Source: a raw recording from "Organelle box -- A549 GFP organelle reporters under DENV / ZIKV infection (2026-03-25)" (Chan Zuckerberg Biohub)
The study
Live A549 human lung adenocarcinoma cells, each well carrying one GFP-tagged organelle marker, were imaged in 3D every 6 h on a spinning-disk confocal in two uninfected replicate wells, a dengue-infected well and a Zika-infected well. The collection allows organelle reporters and label-free cell appearance to be compared with and without infection.

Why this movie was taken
It is one uninfected control field (well A2) among 34 fields recorded with this marker: 16 uninfected, 9 dengue, 9 Zika. Left: GFP-tagged H2BC21, a histone marking chromatin, as the archive's maximum projection, which may not span the cells' whole depth. Right: the same field in label-free phase, reconstructed from brightfield, one plane only. Four frames, at 0, 6, 12 and 18 h after the first; cells can move, divide or detach unseen between them. Scale 0.353 µm per pixel. Fluorescence is reduced in size and shown at fixed contrast with gamma 0.7, so the brightest parts can saturate. Bleaching, drift and focus are uncorrected. No channel reports infection. Fields of one well may overlap and are not independent replicates. The field was not chosen for what it shows and may be uneventful.

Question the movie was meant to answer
Without virus, what do the number, position and shape of the cells and the appearance of their chromatin do, if anything, over 18 h, as a baseline for the infected wells?

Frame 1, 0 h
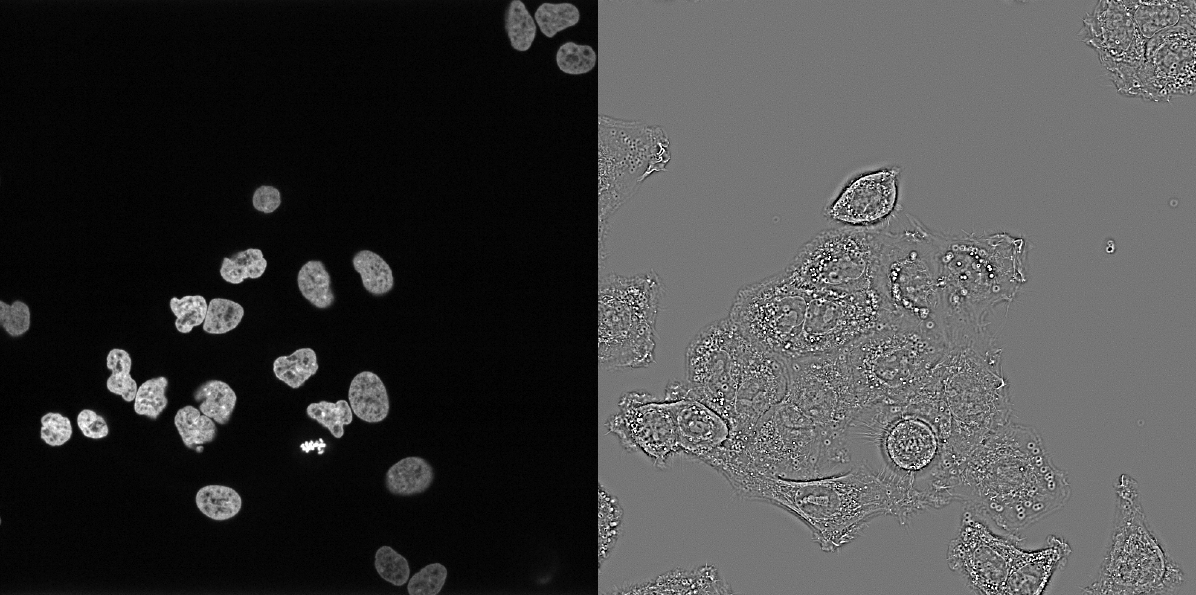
These are A549 lung carcinoma cells growing as an epithelial island with scattered neighbours, and their H2BC21-GFP is built into nucleosomes, so the signal reports where chromatin lies and how tightly it is packed. Between divisions, chromatin fills the nucleus around dark gaps, most of them probably nucleoli; at mitosis it condenses and the cell rounds up. The uninfected field asks how much division, migration and nuclear change these cells show on their own, against which dengue or Zika effects can be judged.

The population is mostly in interphase and actively cycling. Near the island's lower edge, one cell has rounded into a sphere, and its chromatin forms a compact, ragged, very bright bar, consistent with late prometaphase or metaphase. At the left tip, two compact cells with small, bright nuclei may be recent daughters, though no division was seen. Several island nuclei are lobed or deeply notched, and one has a small chromatin bleb or micronucleus beside it, so irregular nuclei already occur without virus. Others are smooth ovals. Some peripheral cells show little or no GFP, perhaps because expression varies or their nuclei lie outside the projected depth. Flat, spread cells and free space around the island leave room to migrate and proliferate.

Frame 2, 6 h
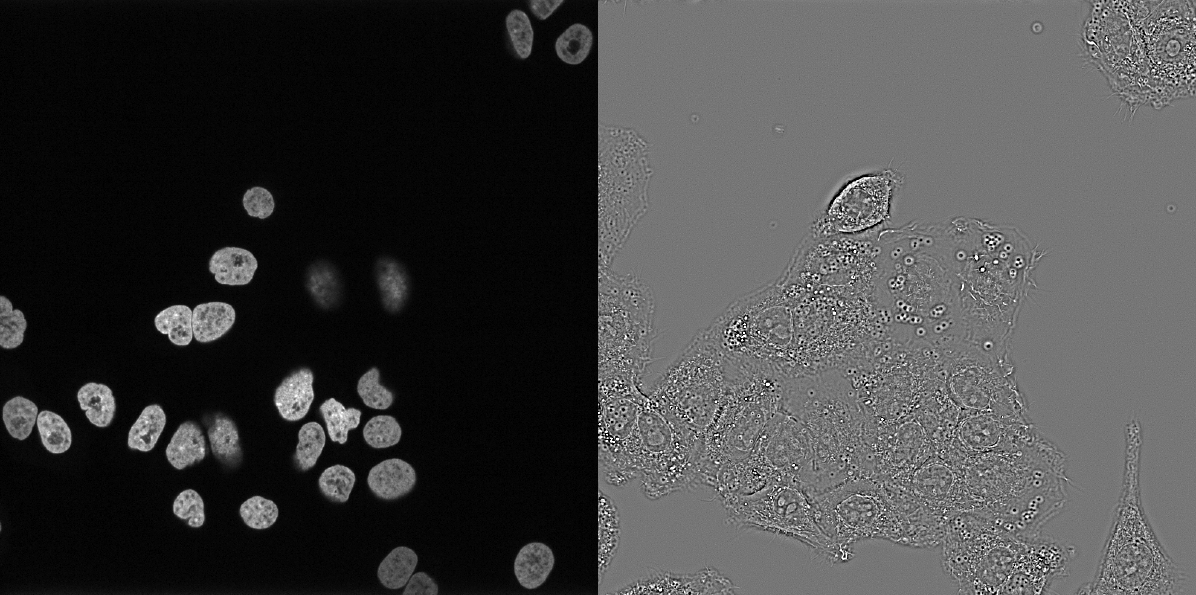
The island is proliferating: over 6 h the metaphase cell has probably finished dividing. Its sphere and condensed bar are gone, and two interphase nuclei lie nearby in flattened cells, showing chromatin decondensation and respreading. Two more divisions probably happened unseen: one large smooth nucleus beside the dividing cell, and the nucleus of the tapered cell on the lower margin, are each replaced by two smaller nuclei.

The compact pair at the left tip has moved outward, met neighbouring cells and enlarged its nuclei, supporting the idea of recent daughters in early G1. Some deeply notched nuclei are now rounder, while one lobed central nucleus stays lobed, so nuclear shape can change without virus, perhaps with changing cytoskeletal load. The earlier micronucleus is no longer distinct.

Two upper nuclei look dim and blurred though their flat, vesicle-rich cells remain, so they probably left the projected depth rather than losing chromatin. Conversely, a nucleus has appeared in the lone tapered cell, favouring depth over expression there.

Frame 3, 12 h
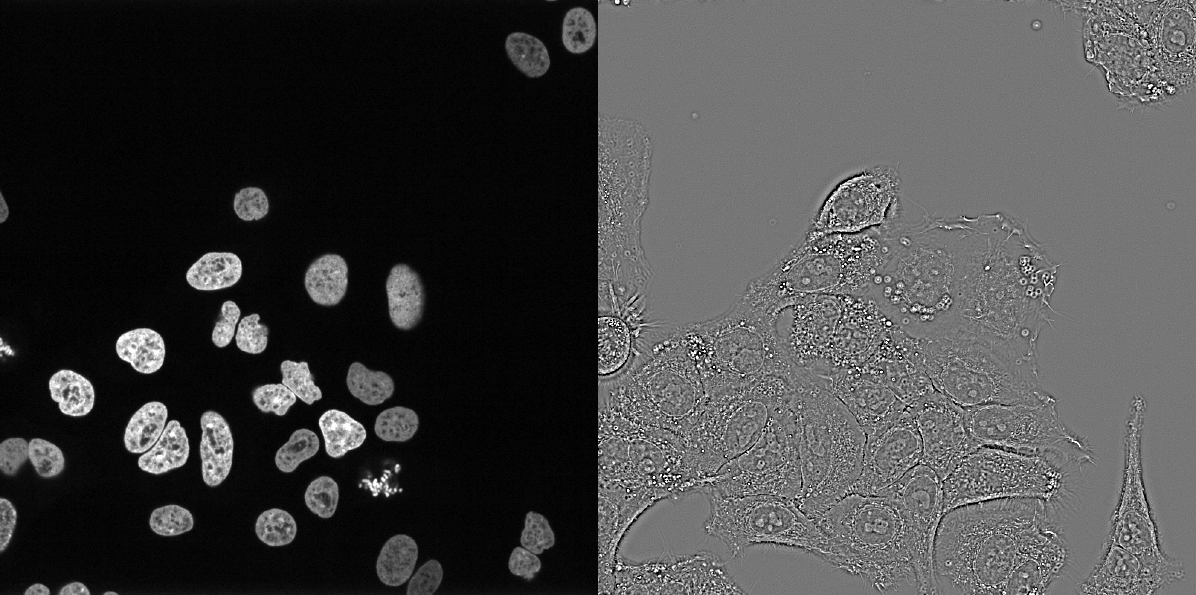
The island keeps proliferating, with cells now caught in mitosis and others apparently preparing for it. At its right edge, a cell has condensed its chromatin into bright, tangled strands and drawn its body narrower and thicker, consistent with prometaphase before full rounding. Apoptosis is less likely, as the chromatin looks like separate chromosomes and the cell is intact. At the left border, another cell has rounded into a sphere held by radiating retraction fibres, with condensed chromatin partly in view.

Five nuclei in the island's left centre have enlarged; in the four sharp in both frames, area grew about 1.3-fold and total H2BC21-GFP nearly doubled, while most neighbours on the right gained little. They have probably replicated their DNA and packed it with new histone, putting them in late S or G2, although depth also affects the signal.

Three further divisions probably went unseen: a smooth upper-island nucleus, a bright central one and that of the lone tapered cell each now have a smaller, often crumpled pair in their place. The tapered outline persists, so failed cytokinesis is possible there.

The two dim upper nuclei are sharp again, which supports a change in depth rather than chromatin loss.

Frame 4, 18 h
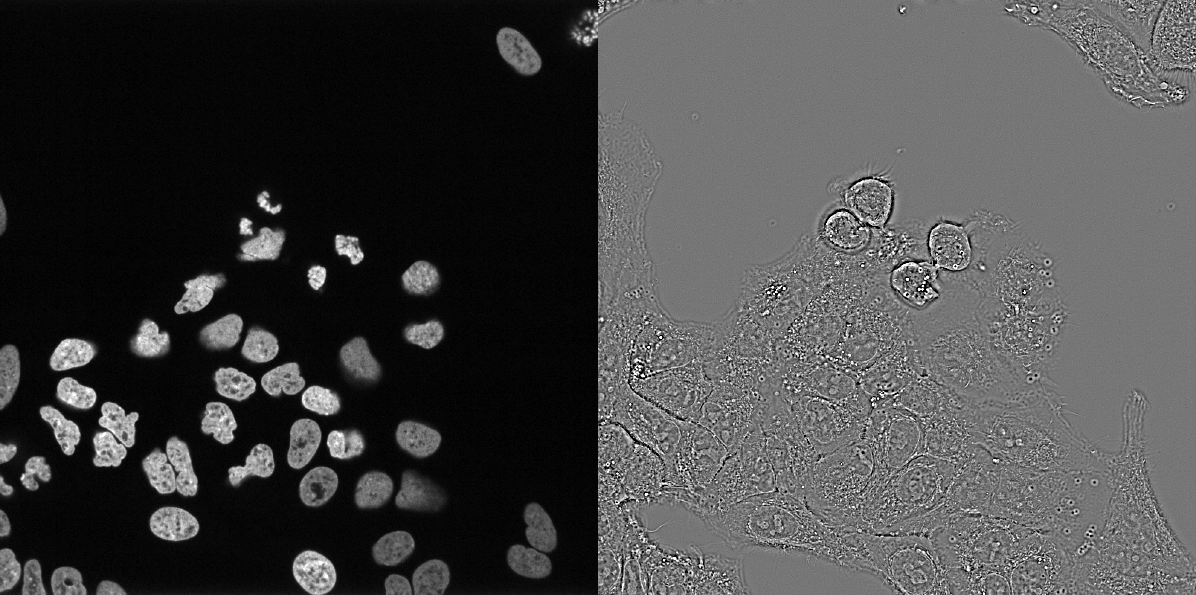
The island has gone through a burst of division reaching well beyond its upper margin. There, two pairs of small round cells with compact, bright chromatin have replaced the top compact cell and a neighbour with a large, smooth nucleus. They are probably daughters in telophase or earliest G1; the matched pairs argue against apoptosis. The two large nuclei on either side of that neighbour have each given way to two smaller ones.

In the left centre, the five enlarged nuclei are gone and about ten lie in their place, each averaging about 150 µm² instead of 240 and carrying close to half the chromatin signal. Halving with doubled number is what division of replicated nuclei predicts, so these cells were probably in late S or G2 at 12 h; a bright central nucleus probably divided too. Many of these new nuclei are lobed or crumpled, so recent mitosis, perhaps with crowding, is a likely cause.

Both cells mitotic at 12 h have lost their condensed figures. The right-edge one has flattened, perhaps leaving two dim nuclei there. At the upper right border, another cell has condensed its chromatin into a ring of clumps, consistent with prometaphase.

Visible nuclei rise from about 35 to nearly 50, partly through movement across the borders. The tapered cell's paired nuclei have smoothed and enlarged, supporting post-mitotic re-expansion, but whether cytokinesis finished remains unclear.

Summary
H2BC21-GFP, built into nucleosomes, reports chromatin as these A549 cells alternate between flat, adherent interphase and rounded, condensed mitosis. At 0 h, one island cell was in late prometaphase or metaphase. By 6 h its condensed bar had gone and two interphase nuclei lay nearby, so it had probably divided, decondensed its chromatin and respread. About two other divisions probably went unseen. By 12 h, a right-edge cell had reached prometaphase and a left-border cell had rounded up, three more nuclei had been replaced by smaller pairs, and five left-centre nuclei had enlarged, with total chromatin signal nearly doubling where focus allowed comparison, probably through DNA replication. By 18 h, those five had given way to about ten nuclei with close to half the signal each, four upper-island cells and a central one had also probably divided, two of them leaving pairs in telophase or earliest G1, and an upper-right cell had entered prometaphase. Meanwhile the island spread and became denser, meeting neighbours on its left by 6 h and the tapered cell by 18 h. Small nuclei enlarged and smoothed in the tapered cell, but crumpled and lobed nuclei remained common elsewhere.

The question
Partly answered. Without virus, visible nuclei rose from about 24 at 0 h to 28, 35 and nearly 50 at successive 6 h steps, through probable divisions and movement across the borders; nuclei wholly inside the field rose from about 20 to 36. About ten divisions, besides that of the right-edge mitotic cell, probably fell between 12 and 18 h. The cells closed gaps while mostly staying flat, rounding mainly around mitosis (0, 12 and 18 h). Interphase chromatin kept its texture and dark gaps, condensing in mitotic cells, while nuclear size and total signal rose before division and fell after it. Lobed nuclei occurred in every frame and were more common still in a field of the other uninfected well, and two nuclei blurred at 6 h but recovered by 12 h, so lobing, dimming or a changed nuclear size alone would not indicate infection. No clear cell death was seen. Six-hour gaps prevent lineage tracking and reliable division rates, and one field cannot represent the wells or show viral effects.

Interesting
1. Many island cells divided in the same 6 h window, after their nuclei had enlarged. They may share recent ancestry and so have matched cycles, or coincide by chance. A well-wide trigger is less likely, as another field of this well gained its nuclei before 12 h. The divisions are likely; the reason for the clustering is a guess. Imaging every 10 min with a FUCCI cycle reporter and lineage tracking would test it.

2. The tapered cell had one visible nucleus at 6 h and two at 12 and 18 h within what looks like one outline. Failed cytokinesis could make it binucleate, or a boundary between daughters may be invisible in phase. Confidence is low. A membrane dye, a midbody marker and frequent 3D imaging would decide.

3. Lobed nuclei were prominent at 18 h, many of them among the probable new daughters, while pairs formed by 12 h had mostly smoothed. This favours incomplete re-expansion after mitosis, though crowding or uneven lamina could contribute. Lobing is clear; the cause is not. Tracking nuclear shape from anaphase at several densities, with lamin A/C staining and actomyosin inhibition, could separate these.

